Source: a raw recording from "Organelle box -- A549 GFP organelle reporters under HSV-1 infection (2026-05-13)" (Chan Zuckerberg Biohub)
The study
Live A549 human lung adenocarcinoma cells, each well carrying one GFP-tagged organelle marker, are left uninfected or infected with mCherry-tagged herpes simplex virus 1 (HSV-1) at MOI 3 and imaged on a spinning-disk confocal.

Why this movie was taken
It is one of 16 infected fields filmed with this marker (well B3); 9 uninfected fields (well A3) are the control. Nobody chose it for what it shows, and it may be uneventful. Four panels of one field: top left, GFP-LAMP1, a lysosome marker (maximum projection, which may not span the cells' whole depth); top right, label-free phase, one plane; bottom left, viral mCherry, which fills infected cells, one plane; bottom right, Hoechst (DNA), one plane. 0.352 µm per pixel. Eight frames, 3 h apart, 0 to 21 h after virus was added; cells can move, divide or detach unseen between frames. Fluorescence is reduced in size, with gamma 0.7 and fixed contrast; the brightest parts can saturate. Bleaching, drift and focus are not corrected. Fields of one well may overlap and are not independent replicates.

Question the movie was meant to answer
Do the LAMP1 signal, cell shape, nuclei and viral mCherry change over 21 h after virus is added, and if so when and in which cells?

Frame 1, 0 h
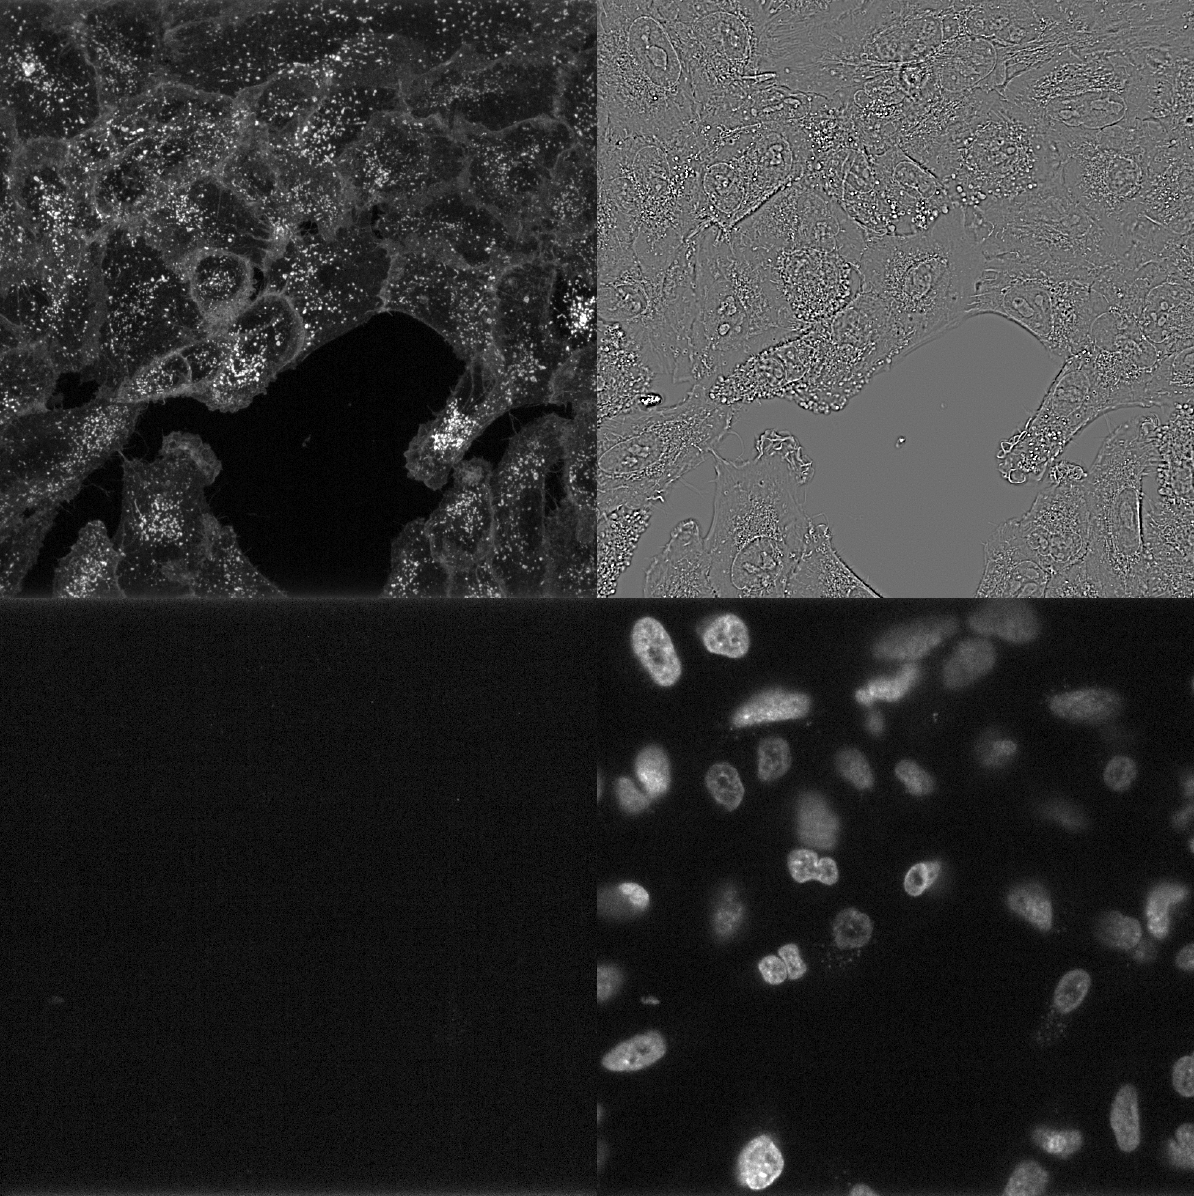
These A549 cells form a flat, uneven epithelial sheet around a bare gap, and each carries GFP-LAMP1, a glycoprotein of the late endosome and lysosome membrane. In healthy cells, lysosomes shuttle along microtubules between the periphery and the area beside the nucleus, degrading endocytosed and autophagic cargo. Here LAMP1 marks many separate puncta, scattered through most cells and clustered beside the nucleus in some, such as the elongated cell reaching into the gap. A fainter signal outlines cell edges, probably GFP-LAMP1 at the plasma membrane, which it can reach in transit or when overexpressed.

HSV-1 is known to deliver its DNA to the nucleus, replicate there in compartments that push host chromatin aside, and remodel the cytoskeleton and membranes. The movie asks whether lysosomes, cell shape and nuclei change as viral mCherry accumulates.

For now the mCherry panel is essentially dark, as expected before viral gene expression; this cannot show which cells virus has entered. Most cells are spread and attached, some with ruffled margins at the gap. Nuclei are mostly smooth ovals with textured chromatin and dark, probably nucleolar, holes. Several are paired or lobed, and differing sharpness partly reflects nuclei lying at different heights, so this variation is the baseline, not infection damage.

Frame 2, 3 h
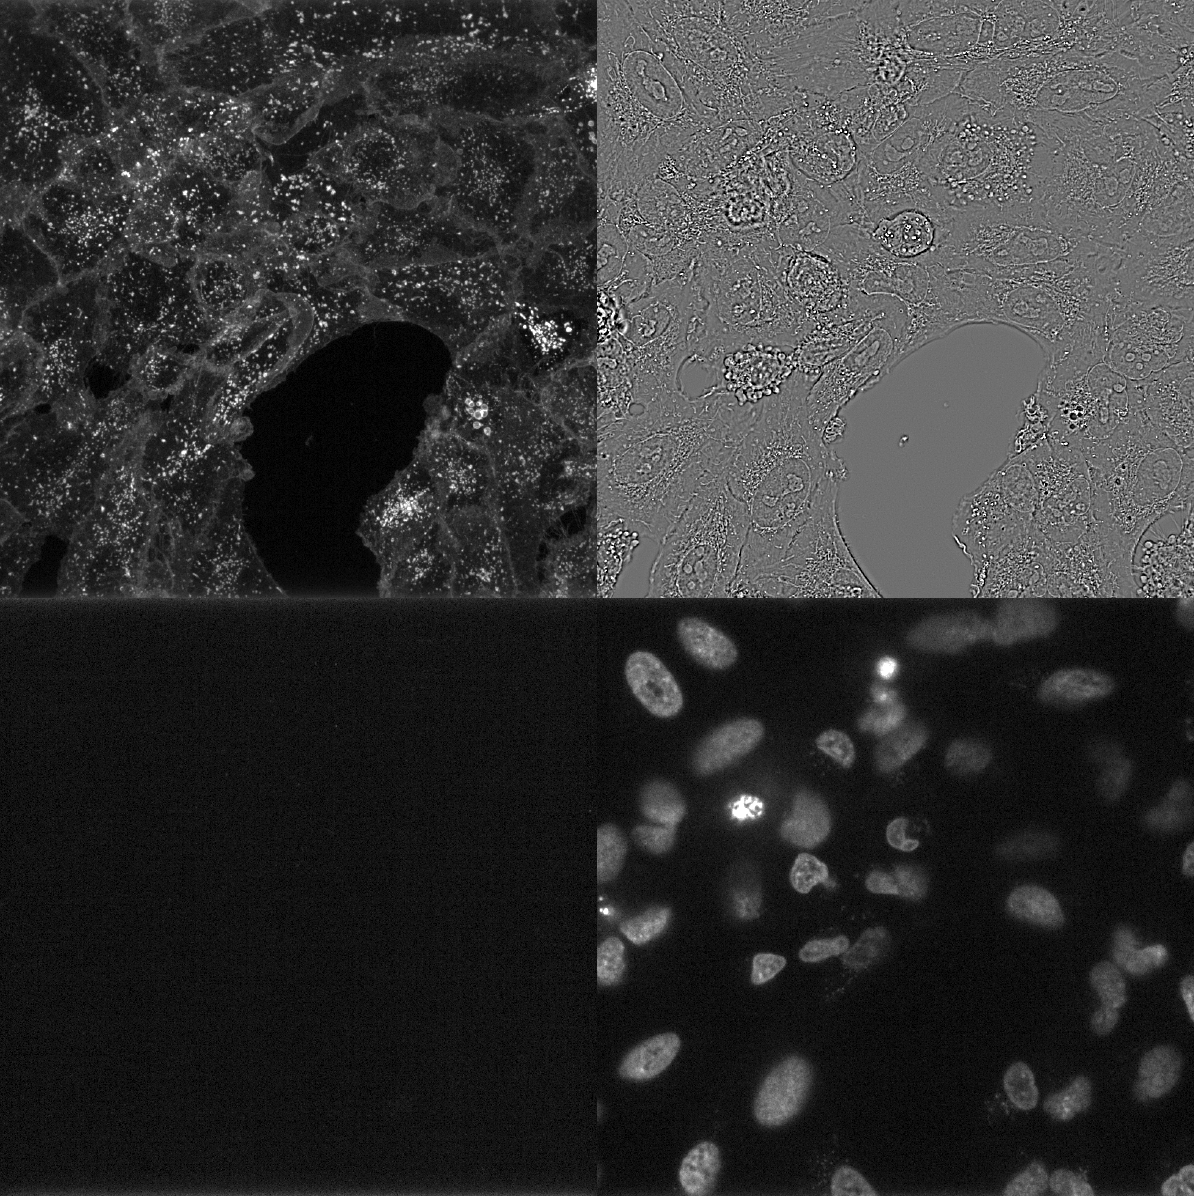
Virus has yet to produce detectable gene product: mCherry stays dark at 3 h. HSV-1 immediate-early and early genes can be active by now in other cells, so this does not exclude entry.

The sheet is still migrating. Cells on both sides have spread into the gap, narrowing it and bringing lower-left cells against the sheet above, which implies working actin and adhesion.

A few cells have condensed their DNA. One nucleus is now compact, intensely Hoechst-positive clumps in a rough, lumpy cell; another is a small dense ball, and bright fragments sit at the left edge. The ball and fragments suggest apoptosis; the clumped nucleus could instead be entering mitosis. Without mCherry, neither can be tied to virus. A crescent nucleus in a rounded cell is probably indented by a vacuole or engulfed material.

Most cells keep scattered LAMP1 puncta, but a few near the right side hold coarse clusters or ring-like LAMP1 vesicles, probably enlarged endolysosomes. One bright cluster was there at 0 h, so this is not clearly an infection response.

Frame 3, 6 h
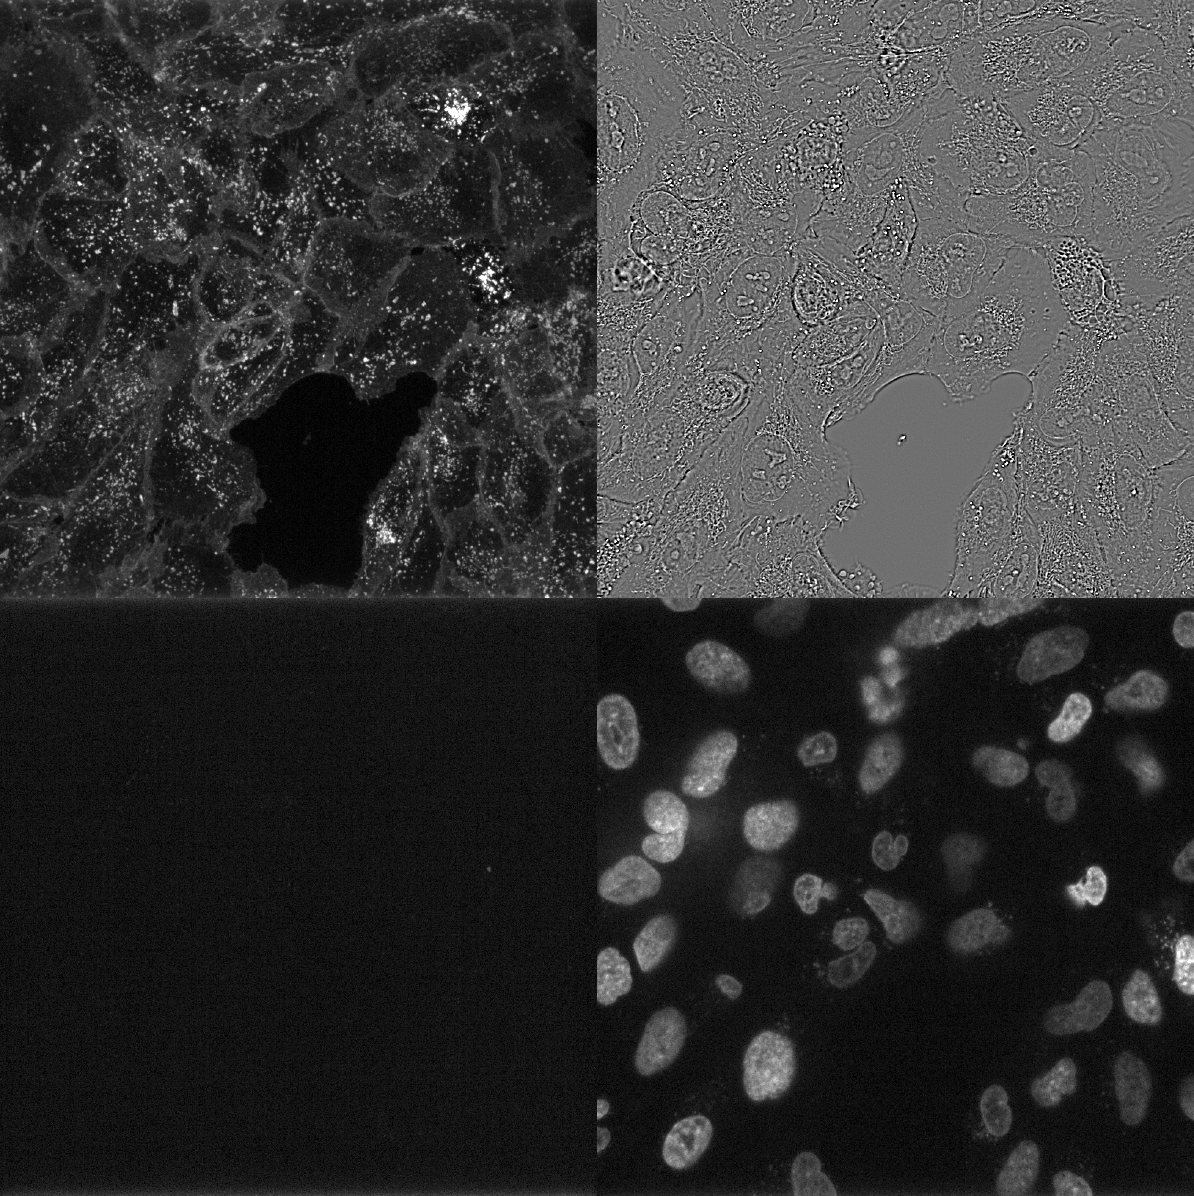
The infected sheet still behaves mostly like a healthy migrating epithelium at 6 h. A broad, flat cell has advanced into the gap from above and lower-left cells have spread further in, so actin-driven crawling continues. Viral mCherry still fills no cell. One speck overlies a shrunken, granular cell beside the gap's upper right, but a point is more likely debris or lysosomal autofluorescence than viral expression.

That cell has a bright, jagged nucleus and coarse LAMP1 clusters, suggesting stress or early death with swollen or crowded endolysosomes. A second cell nearer the top has an intense LAMP1 cluster beside a bright but smooth nucleus. Similar clusters existed before, so infection need not be the cause. Elsewhere LAMP1 stays punctate and nuclei keep their texture and nucleolar holes, without clear chromatin margination.

The clumped nucleus is gone with no obvious daughter pair, leaving mitosis or detachment unresolved. What is probably the earlier crescent nucleus is now bilobed in a more elongated cell, arguing against death there.

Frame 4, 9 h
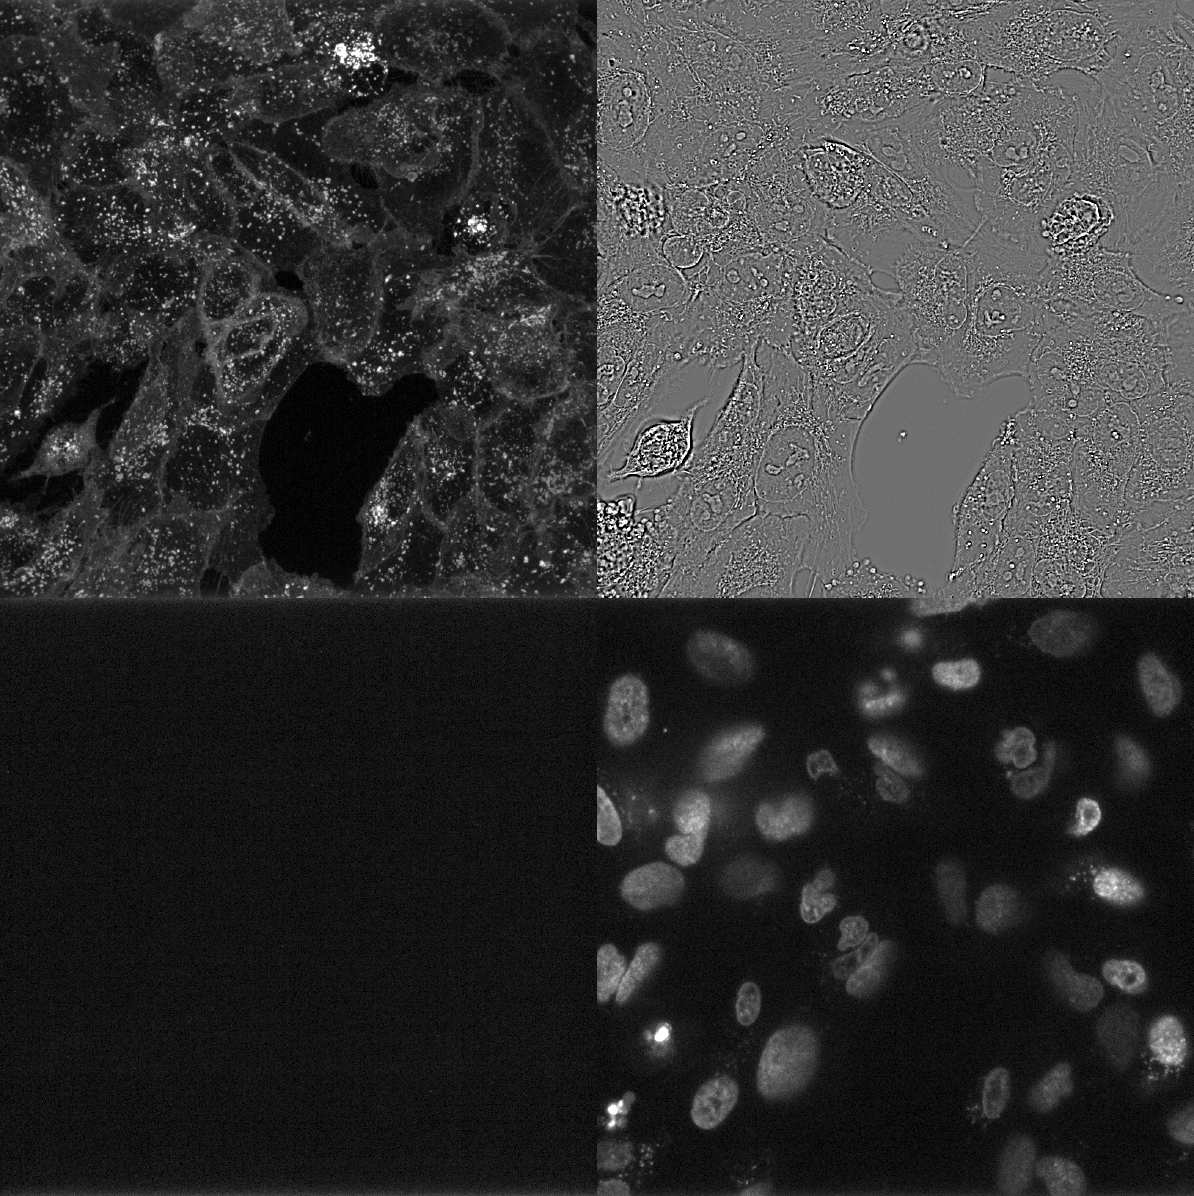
At 9 h individual cells are failing while the rest of the sheet keeps moving, still without detectable viral mCherry. At the lower left, a cell has pulled into a dense spindle held by thin tethers, probably retraction fibres, and a new gap has opened around it. Its DNA is a small, very bright ball, and bright fragments lie in a coarse, granular cell below it. Pyknosis and fragmentation suggest apoptosis, though whether virus, Hoechst or imaging stress, or background death drives it is unresolved. LAMP1 remains punctate in the spindle cell, over a raised haze probably due to its thickness.

The granular cell by the original gap has rounded further around its LAMP1 cluster, and its nucleus is smaller and hollow-looking, supporting decline. By contrast, the other cell with a bright LAMP1 cluster has apparently migrated with its nucleus smooth, so clustering alone does not signal death.

The original gap has narrowed from the left, while small openings appear between cells elsewhere. The earlier mCherry speck has vanished, which fits debris.

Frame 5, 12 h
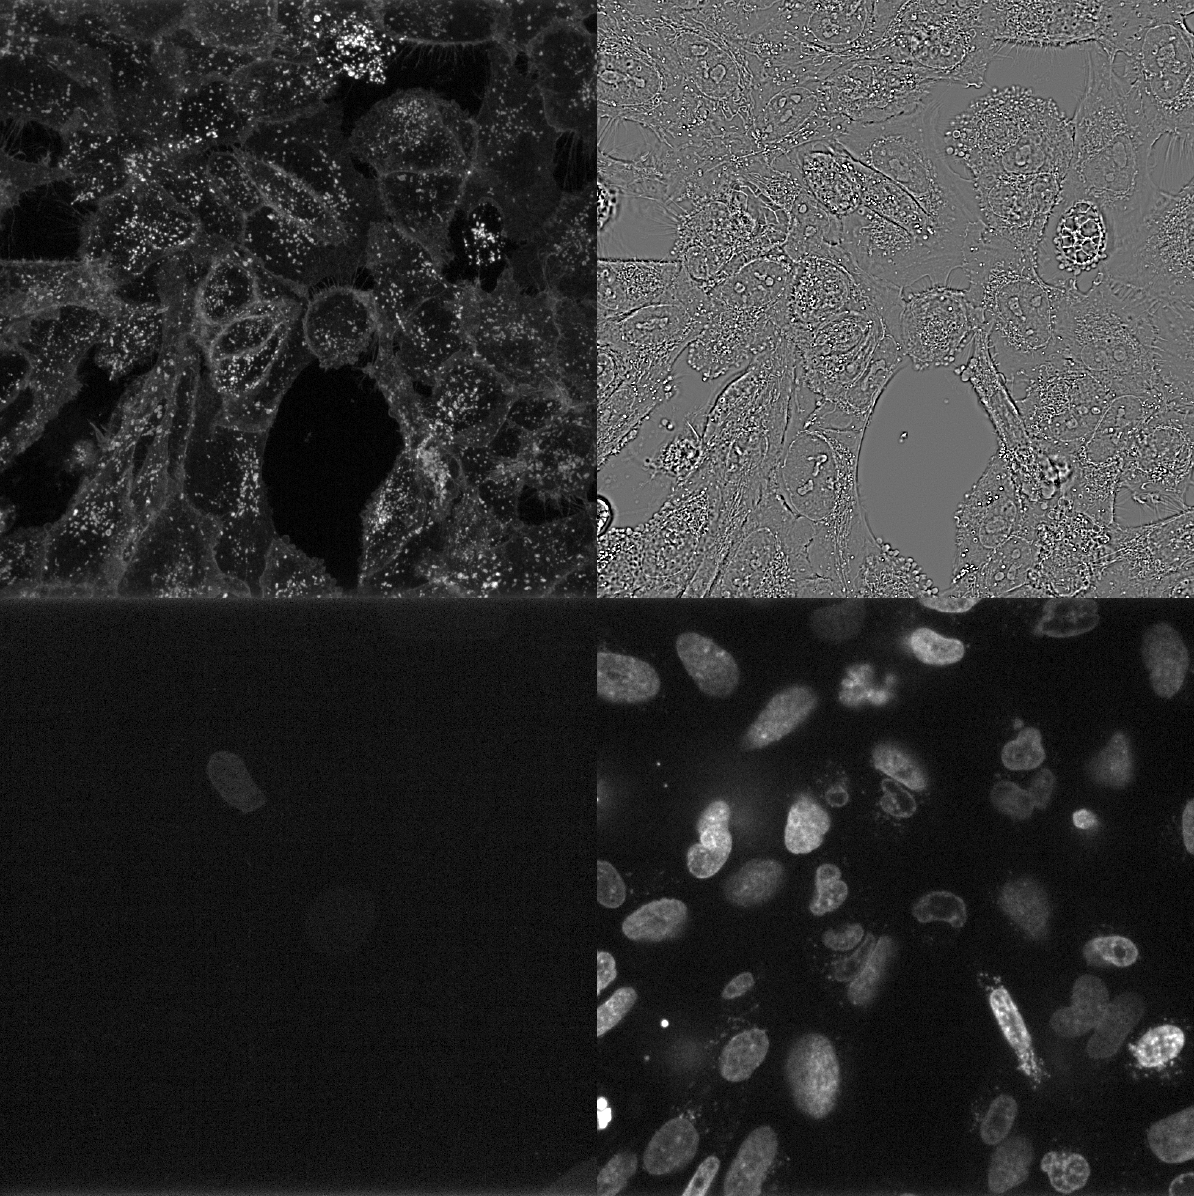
Viral gene expression becomes visible at 12 h, first in a few cells. mCherry faintly fills a compact oval cell in the upper-left sheet, whose small nucleus is now a Hoechst ring, and a cell cut by the lower-right edge whose nucleus is also rimmed. It is weaker in the cell above the original gap. That cell was spread at 9 h; it has rounded up, leaving fine retraction fibres, and its kidney-shaped nucleus has a bright rim around a hollow centre. Together these suggest productive infection: replication compartments probably push chromatin to the nuclear edge, as described for HSV-1 in other cells [PMC6832731], while adhesions and cytoskeleton yield. Similar retraction and a rimmed nucleus at the top edge come with barely detectable mCherry.

The sheet is now withdrawing, with new gaps and fibre-lined edges, although the original gap has not reopened. Loosening probably extends beyond the visibly mCherry-positive cells.

LAMP1 stays punctate in the rounded cell, with a brighter margin probably due to thickness. The declining granular cell is now foamy with vacuoles and a smaller nucleus, without mCherry. The pyknotic spindle cell has collapsed or detached, leaving debris.

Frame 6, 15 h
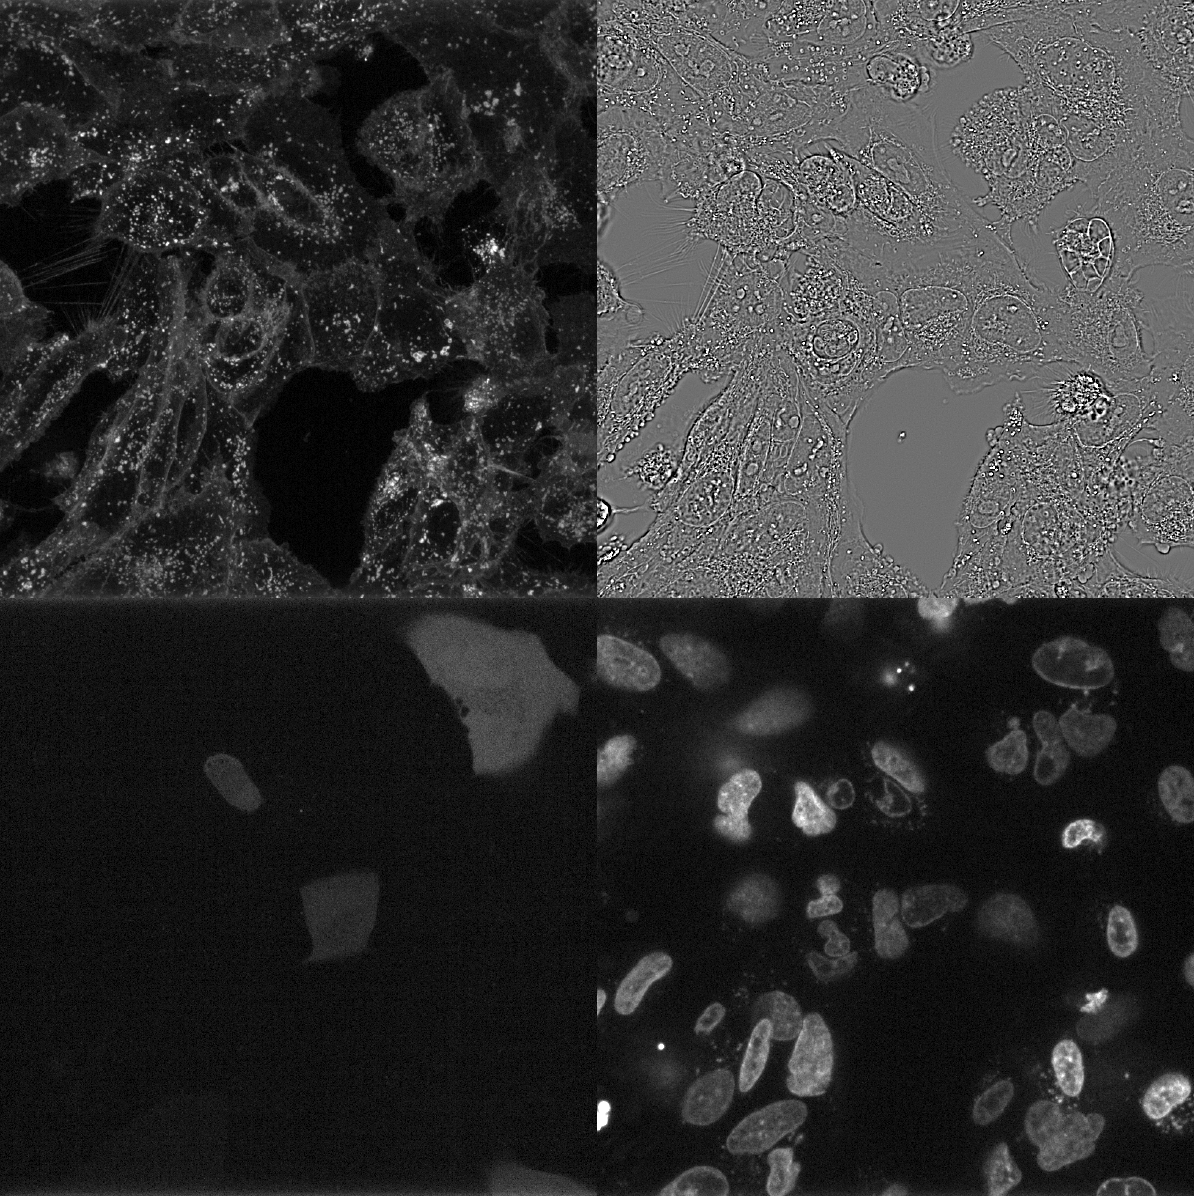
By 15 h viral gene expression has strengthened in a minority of cells, and it does not require rounding. mCherry now fills a broad, flat cell at the upper right, probably the cell seen at the top edge. Its large nucleus has a thin Hoechst rim around a largely cleared interior, as expected if replication compartments displace chromatin. The same mCherry area encloses a second, unrimmed nucleus, probably one that lay in a separate, mCherry-dark cell at 12 h, so this cell is either binucleate or has already merged with a neighbour. LAMP1 puncta there are less than half as dense as in mCherry-dark cells, with a few coarser clumps.

The mCherry-positive cell above the gap is also brighter but has flattened again into the sheet, so its rounding at 12 h was reversible and not a reliable sign of advancing infection. The oval cell stays compact, with its ring nucleus; a neighbouring hollow nucleus lacks mCherry, so rimming alone does not identify expression. The lower-right cell brightens, and a broad cell near the bottom left turns weakly positive.

Death or stress continues without mCherry: fragmented DNA marks a rounded upper body, and vacuoles crowd the foamy cell's crescent nucleus. A newly rounded cell with jagged, condensed DNA could be dying or mitotic. The left sheet has retracted further, leaving long fibres.

